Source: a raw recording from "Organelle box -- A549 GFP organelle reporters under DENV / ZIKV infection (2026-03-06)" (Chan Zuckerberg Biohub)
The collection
Live A549 human lung adenocarcinoma cells, each well carrying one GFP-tagged organelle marker, were imaged in 3D every 6 hours on a spinning-disk confocal, in two uninfected wells, one Dengue-infected well and one Zika-infected well per marker. It lets organelles be compared between infected and uninfected cells.
This movie: one field of well C3, exposed to Dengue virus; it was not chosen for what it shows and may be uneventful. Left, GFP-tagged VPS35, a marker for retromer and endosomes, as a maximum projection that may not span the whole cell depth (gamma 0.7; the brightest parts can saturate). Right, label-free phase, a single plane. Both are grey. Four frames, at 0, 6, 12 and 18 h after the first; filming began a few hours after virus was added, dose not given. 0.353 µm per pixel. No channel reports which cells are infected, and cells can move, divide or detach unseen between frames. Bleaching, drift and focus are not corrected. Other fields share the same contrast; fields of one well may overlap and are not independent replicates.

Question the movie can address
Do the VPS35 signal and the appearance of the cells change over 18 h in a Dengue-exposed well, and if so how, compared with uninfected and Zika-exposed wells?

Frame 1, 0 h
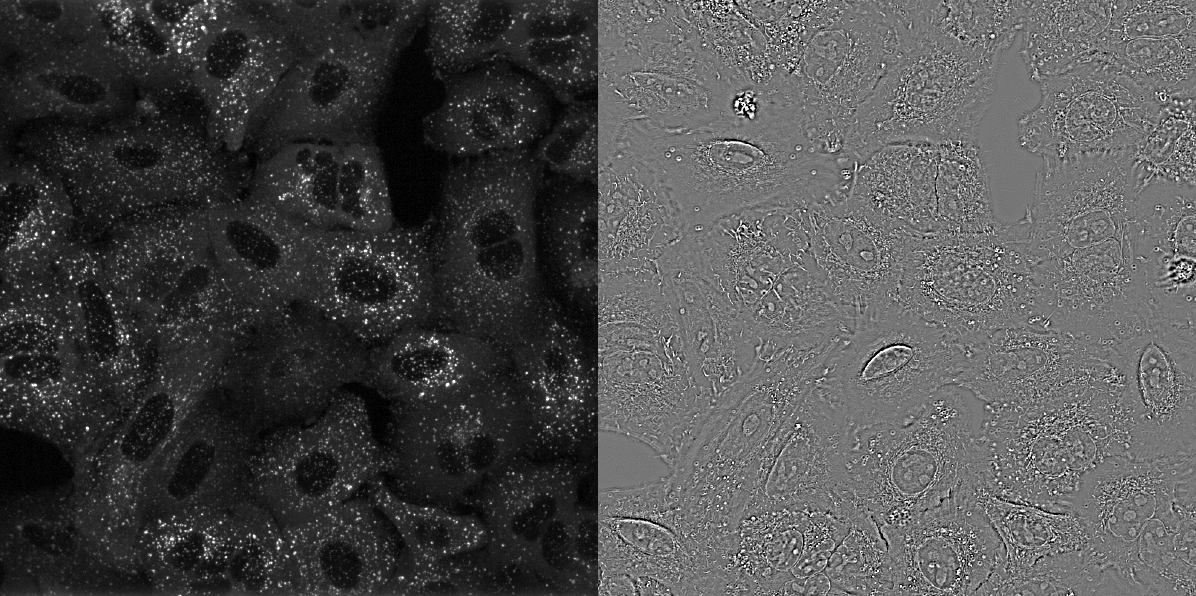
VPS35 is the core of retromer, a complex that normally cycles between the cytosol and endosomes. On endosomes it gathers receptors and transporters into tubules bound for the Golgi or plasma membrane, sparing them from lysosomal breakdown. In other work, Dengue virus enters by endocytosis, fuses mainly from late endosomes (PMC2592694) and then replicates on remodelled ER. The experiment therefore asks whether the endosomal system changes as infection may proceed. Since filming began hours after virus was added, this is not a pre-infection baseline.

The A549 cells form a nearly confluent, spread epithelial layer with a few cell-free gaps. Retromer sits on many discrete endosomes over a diffuse cytosolic haze, while the nuclei largely exclude it; puncta over nuclei probably lie above or below them in the projection. Cells already differ: some pack bright endosomes around the nucleus, whereas neighbours carry sparse, dim ones. Differing reporter expression, cell thickness or endosomal state could explain this, so bright cells cannot be called infected. Beside the gap, two nuclear shadows lie side by side with smaller round exclusions, possibly nuclear lobes or vacuoles; phase shows a dark line running between the two, so they are probably a tightly packed pair of cells, perhaps recent daughters. Another cell has two abutting nuclei, from recent division or binucleation. Two compact refractile bodies are probably dying cells or remnants. Both carry a smooth VPS35 haze about three times brighter than their immediate surroundings.

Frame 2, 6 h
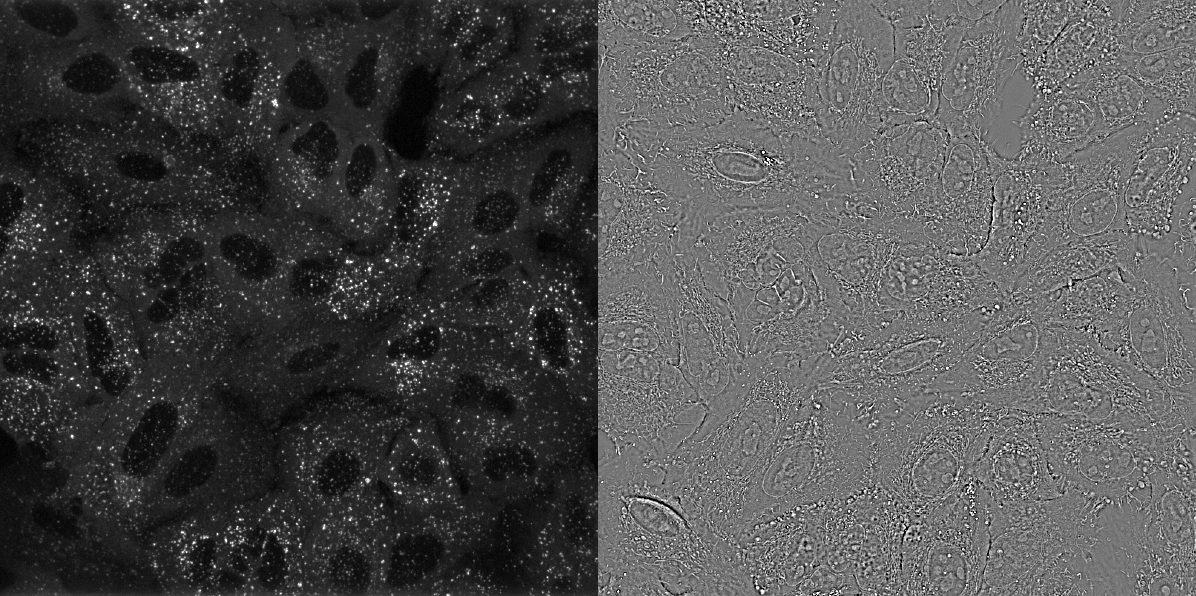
The epithelial layer is still filling in: cells have spread or moved into the upper gap, which has shrunk from about 930 to 250 µm², and the lower-left gap is largely covered. More nuclei crowd the upper field, consistent with division or migration, although no mitosis was caught. Left of the upper gap, for instance, two nuclei with a border between them now lie where one lay before. Both refractile bodies are gone, having probably detached or drifted away.

Retromer remains on discrete endosomes over a cytosolic haze, with no field-wide loss or swelling: there are about 49 puncta per 1000 µm² of cell, against 48 before. Its arrangement does change locally. Near the centre, where endosomes ringed a large nucleus, a probable match about 19 µm away has them gathered beside it, their mean position some 6 µm off the nuclear centre. To its upper right a second bright cell has appeared. The match's nucleus looks about a quarter smaller than before, so these two may be daughters of the original cell, sharing its endosomes. Alternatively, the bright neighbour migrated in and the cell repolarised as it moved. Dynein, which draws retromer-bearing endosomes toward the juxtanuclear centrosome region in other cells (PMC2714578), could gather the cluster in either case. A Dengue effect is possible but unsupported, since identities are uncertain across 6 h and scattered and clustered patterns coexisted at 0 h. The phase image shows no widespread rounding or other cytopathic change.

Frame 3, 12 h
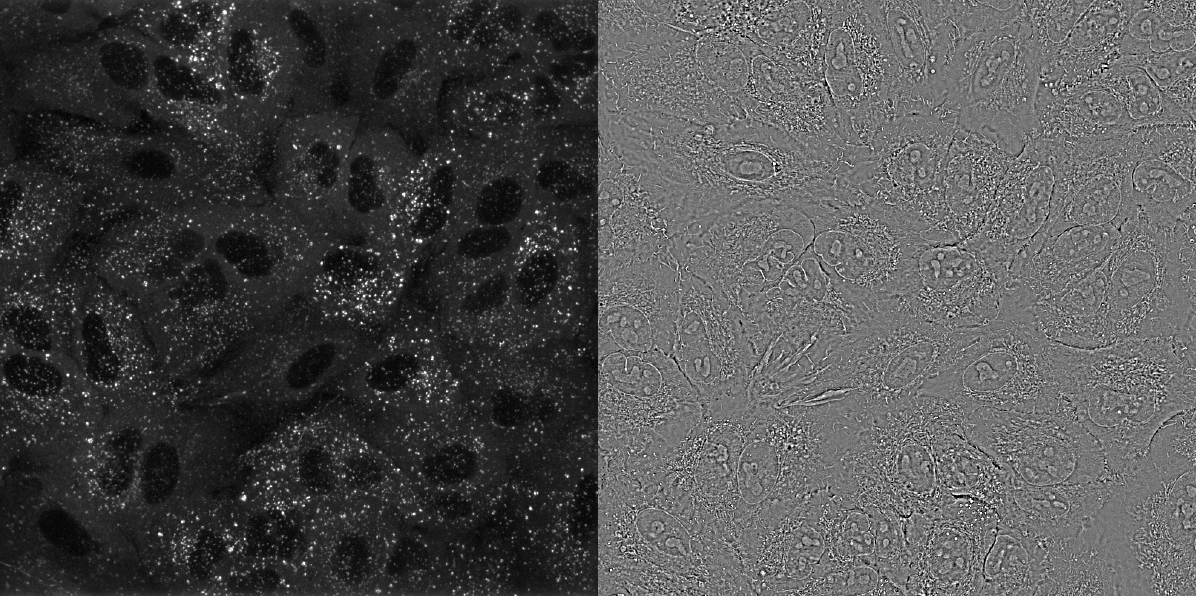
The monolayer finishes closing: a thin sheet of cytoplasm with sparse retromer puncta now covers the upper pocket, which was empty of VPS35 signal at 6 h. Its cytosolic haze is close to the field's usual level. The sheet stays motile, with neighbours shifting by up to about a nuclear width.

Retromer-bearing endosomes stay clustered beside the nucleus in several probable matches, but cluster and nucleus change their relative positions. The central cell's cluster has turned by about 35°, from mostly right of its nucleus to mainly below it, while staying about 6 µm off the nuclear centre. In the cell to its upper right the endosomes seem to have swapped right for left; there the cluster moves little, and the nucleus appears to have shifted about 10 µm past it. A centrosome-centred endosome pool whose bearing changes as nuclei and cells reposition could explain this, supporting repolarisation over continued collapse of endosomes toward the nucleus. With 6 h between frames, identity swaps remain possible.

Puncta show no general swelling or loss, and bright and sparse cells still coexist. In phase, cells stay spread; new straight ridges left of centre, which also carry faint VPS35 lines, are probably membrane folds or retracting edges under tension. Nothing here points specifically to Dengue, though early or infrequent infection could go undetected.

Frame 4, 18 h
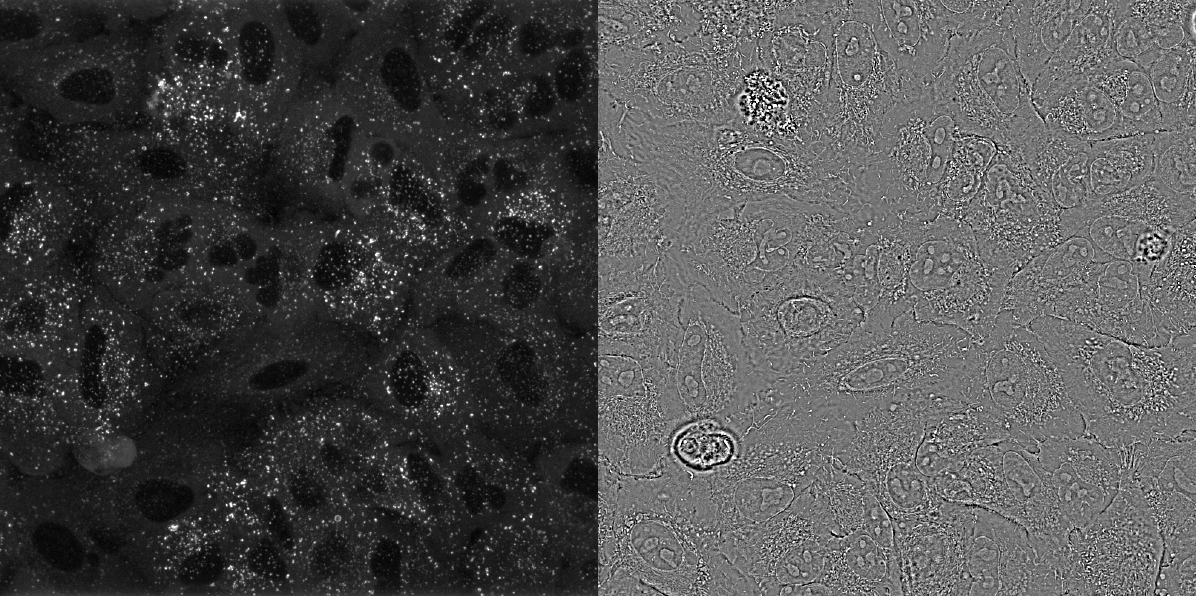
Most of the epithelial layer stays spread and intact, but a few cells or cell remnants now look abnormal. In phase, a coarse, granular, blebbed body lies near the upper left, a refractile rounded body at lower left, and a smaller one at right. The lower-left body carries smooth VPS35 haze, two to three times brighter than its surroundings, with few resolved puncta, as if retromer has dispersed or the body sits above focus. Apoptosis is likely for the granular body, which also has a hazy patch; the bright puncta beside it may belong to a neighbour, since endosome-rich cells already lay there at 6 and 12 h. The bilobed lower-left body could be dividing, but it shows no chromosome shadow, whereas a rounded, probably mitotic cell in an uninfected well shows one and keeps bright puncta; death is therefore somewhat more likely. At right, a hazy sphere indents a nucleus, perhaps a remnant lying on, or engulfed by, a neighbour.

Elsewhere, retromer stays on discrete endosomes without general swelling or loss. The central cell's probable match keeps its endosomes beside the nucleus, shifted toward its lower right, still consistent with a mobile perinuclear pool. The ridges left of centre have gone, so they were transient. Several nuclei look lobed, with small round exclusions nearby, possibly micronuclei or vacuoles, though similar shapes occurred earlier.

Similar refractile bodies were present here at 0 h, and rounded or granular ones occur in uninfected and Zika-exposed wells too, so these few cannot be attributed to Dengue.

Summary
Retromer, containing VPS35, cycles between cytosol and endosomes, where it rescues receptors and transporters from lysosomal breakdown. Throughout, these A549 cells hold it on discrete endosomes over a cytosolic haze, with bright and sparse cells side by side. At 0 h the epithelial layer has cell-free gaps. By 6 h cells have spread or moved into them, shrinking the upper gap by about three quarters; a thin cell sheet covers the rest by 12 h. Meanwhile, endosomes rearrange locally: the central cell's probable match goes from a ring around its nucleus (0 h) to a cluster about 6 µm off the nuclear centre, lying right (6 h), below (12 h) and lower right (18 h). A smaller nucleus and a new bright neighbour at 6 h suggest that this cell may have divided. Dynein-driven gathering near the centrosome, known in other cells (PMC2714578), would explain the cluster, but no centrosome is labelled. At 18 h most cells remain spread, while a granular body at upper left is probably dying; a rounded lower-left body is more likely dying than dividing. Two refractile bodies were already present at 0 h.

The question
Retromer shows no field-wide loss, swelling or dispersal over 18 h. Puncta stay at 48–51 per 1000 µm² of cell, their apparent width (about 0.55 µm, near the image's resolution) does not change, and the cytosolic haze ends where it began. The change is local repositioning, mostly by 6 h, alongside gap closure. Cell appearance changes through crowding and a few rounded or granular bodies, without widespread cytopathic change. The comparison, with two uninfected fields (one per well), two Zika fields and one more Dengue field, shows no difference specific to Dengue: puncta densities overlap (41–51 uninfected, 43–46 Zika, 43–46 in the other Dengue field) at the same apparent width. Gaps shrink in every field, and rounded or refractile bodies occur in uninfected and Zika wells; one-sided endosome clusters appear in an uninfected well too. Starting cell cover differed (69–71% uninfected, 81–86% Zika, 92–97% Dengue), fields of one well are not replicates, infected cells are unidentified, and filming began after virus was added. A small effect, or one in a few cells, is not excluded.

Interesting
1. Retromer abundance may be a lasting trait of each cell. A probable match just below the centre, recognised by its oval, bright-rimmed nucleus, lies in a region among the poorest fifth of the field for VPS35 puncta in all four frames. An oval-nucleus cell at upper left has ordinary puncta numbers, but they are dim in the first three frames. Reporter expression or endosomal state could explain this. Moderate confidence; track cells at short intervals and stain endogenous VPS35 with a Dengue antigen.

2. Lobed nuclear shadows with small round exclusions appear at 0 h and look more frequent at 18 h. They could be micronuclei, multinucleation, overlapping nuclei or vacuoles. Similar shapes occur in an uninfected and a Zika well, so they need not reflect infection. The shapes are clear, but their identity and increase are uncertain; test with DNA and lamin staining, counting across all wells.

3. Refractile bodies at 0 h and 18 h share a smooth VPS35 haze brighter than their surroundings, whereas a rounded, probably mitotic cell in an uninfected well keeps bright puncta. Retromer may leave endosomes during death but not during mitotic rounding, though focus and overlap could mislead. Low confidence; test with full z-stacks, annexin V or caspase reporters, and mitotic markers.

